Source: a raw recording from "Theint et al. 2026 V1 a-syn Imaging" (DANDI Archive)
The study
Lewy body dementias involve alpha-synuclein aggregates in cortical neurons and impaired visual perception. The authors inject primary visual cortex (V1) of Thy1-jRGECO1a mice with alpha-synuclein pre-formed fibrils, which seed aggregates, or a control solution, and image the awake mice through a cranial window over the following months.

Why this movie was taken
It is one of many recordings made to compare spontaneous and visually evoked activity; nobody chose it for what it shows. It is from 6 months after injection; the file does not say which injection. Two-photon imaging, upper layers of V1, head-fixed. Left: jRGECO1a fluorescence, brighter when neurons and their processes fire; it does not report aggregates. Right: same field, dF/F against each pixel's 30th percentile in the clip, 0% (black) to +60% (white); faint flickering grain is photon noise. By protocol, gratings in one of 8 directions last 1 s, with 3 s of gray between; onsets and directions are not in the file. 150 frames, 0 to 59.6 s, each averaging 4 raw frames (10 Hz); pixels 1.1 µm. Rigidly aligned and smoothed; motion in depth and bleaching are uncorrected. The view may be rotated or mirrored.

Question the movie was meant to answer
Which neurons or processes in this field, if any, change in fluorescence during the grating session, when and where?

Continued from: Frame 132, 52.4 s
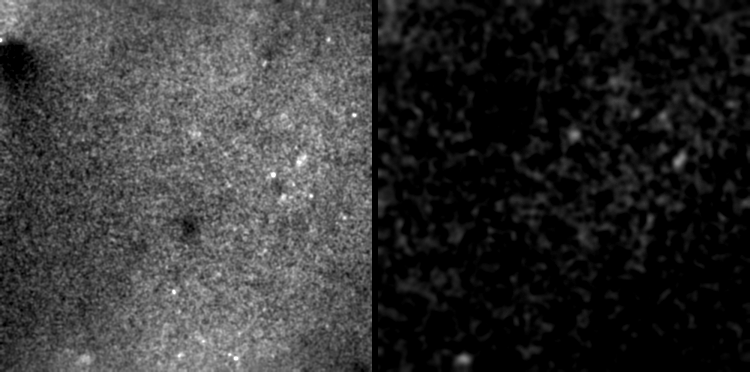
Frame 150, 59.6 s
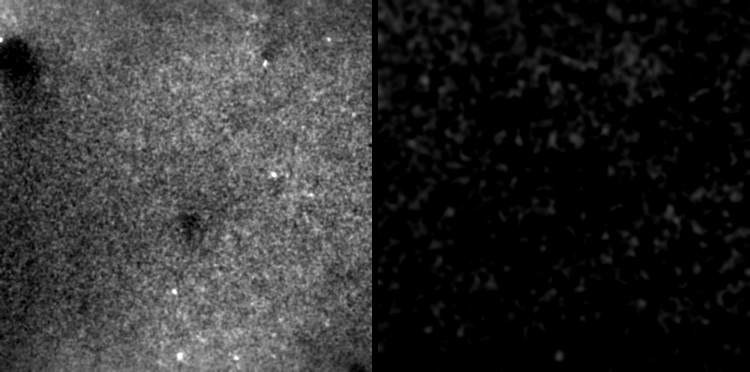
The network ends the recording by alternating between lulls and weak, diffuse rises, while different processes brighten in turn and the lower-edge structure responds once more. After a lull at 52.8 s, a process in the upper tissue fires strongly, about 64% above its surroundings at 53.2 s, and decays over 0.8 s; two others stand out at 53.6 s. A further lull comes at 54.4 s.

A rise at 55.6 s is broad and leaves the upper tissue raised mainly toward the large vessel at 56.0 s. The vessel lumen brightens too, so this is partly stray light. The lower-edge structure responds from 56.0 s at 26-27% and decays over about 1.2 s, its fifteenth response at 4 s spacing. The weak rise at 58.4 to 58.8 s falls between onsets and is probably spontaneous or delayed. Separate sites are active at 57.2 to 58.0 s, one lower process lasting to 58.4 s or later. By 59.6 s nearly all tissue is at or below baseline.

The clip thus holds two kinds of activity: compact responses locked to the presumed gratings, and patchy firing between them. Cell bodies are not clearly resolved, and no effect of aggregates can be judged.

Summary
Input to V1 excites pyramidal neurons. When they spike, calcium enters their dendrites, axons and cell bodies, and jRGECO1a brightens; in these mouse lines it loses half its signal in 0.11-0.18 s [PMC6181368], so signals lasting a second mean continued firing or slow calcium clearance. Cell bodies are not clearly resolved; active sites are about 10 µm across, blur included.

Activity follows a 4 s rhythm, the grating interval. At 0, 4, 8 and so on to 56 s, the lower-edge structure rises, on average 20-53% above its surroundings in the first 0.8 s, at all 15 onsets, decays over about 1.5 s and is near baseline late in each cycle. A site just below the small vessel joins at most onsets, with variable strength. Field-wide brightness also rises at onsets, then usually dips below its local level about 0.8 s later.

Other processes fire between onsets, most strongly just above the small vessel at 18.4-19.6, 23.2-23.6 and 42.0-43.6 s. Diffuse neuropil falls most at 36.8-37.6 s, by up to 15%, while bright puncta are unchanged. A slow overall decline fits bleaching or falling activity.

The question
The movie answers this largely. The lower-edge structure and the site below the small vessel are the best candidates for visually driven responses. The first responds to every stimulus, so it is broadly tuned or signals stimulus onset. A process among the puncta is clearly active only at 0, 20, 32 and 52 s, and onset patterns 32 s apart are more alike than chance predicts, as expected if eight directions repeat in a fixed order and this process prefers two of them. The fine spatial pattern follows the 4 s cycle here and in two other grating recordings checked, but not in a recording of this mouse at 4 months in front of a black screen.

The onset flash is not itself neural. It is nearly equal in absolute size in vessel lumen, dim tissue and bright tissue, so it is probably light from the screen. Onset times are inferred from the rhythm, not logged. Movement locked to the stimulus is possible, but the brightest puncta and lateral position hardly follow the cycle. Around 33-35 s movement in depth probably does contribute. Without the injection's identity, no aggregate effect can be judged.

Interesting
1. Several bright puncta persist throughout with little change. They are probably lysosomes filled with calcium-insensitive indicator, a known feature of jRGECO1a [PMC4846379]. I am confident they persist, moderately of their identity. LAMP-1 staining, with phosphorylated alpha-synuclein staining as a contrast, would test this.

2. Neuropil brightness tends to dip about 0.8 s after onsets and recover before the next. Suppression after the stimulus, or movement locked to it, could explain this. Confidence is high for the rhythm and low for the cause. Logged stimuli, pupil and running records, and a calcium-independent marker would separate these.

3. The process above the small vessel fires repeatedly at one spot, mainly in the later part of the gray periods. It may be suppressed by gratings, respond to their end with a delay, or be spontaneous. Confidence in identity is high, in the cause low. Varying the gray interval and repeating each direction would distinguish these.

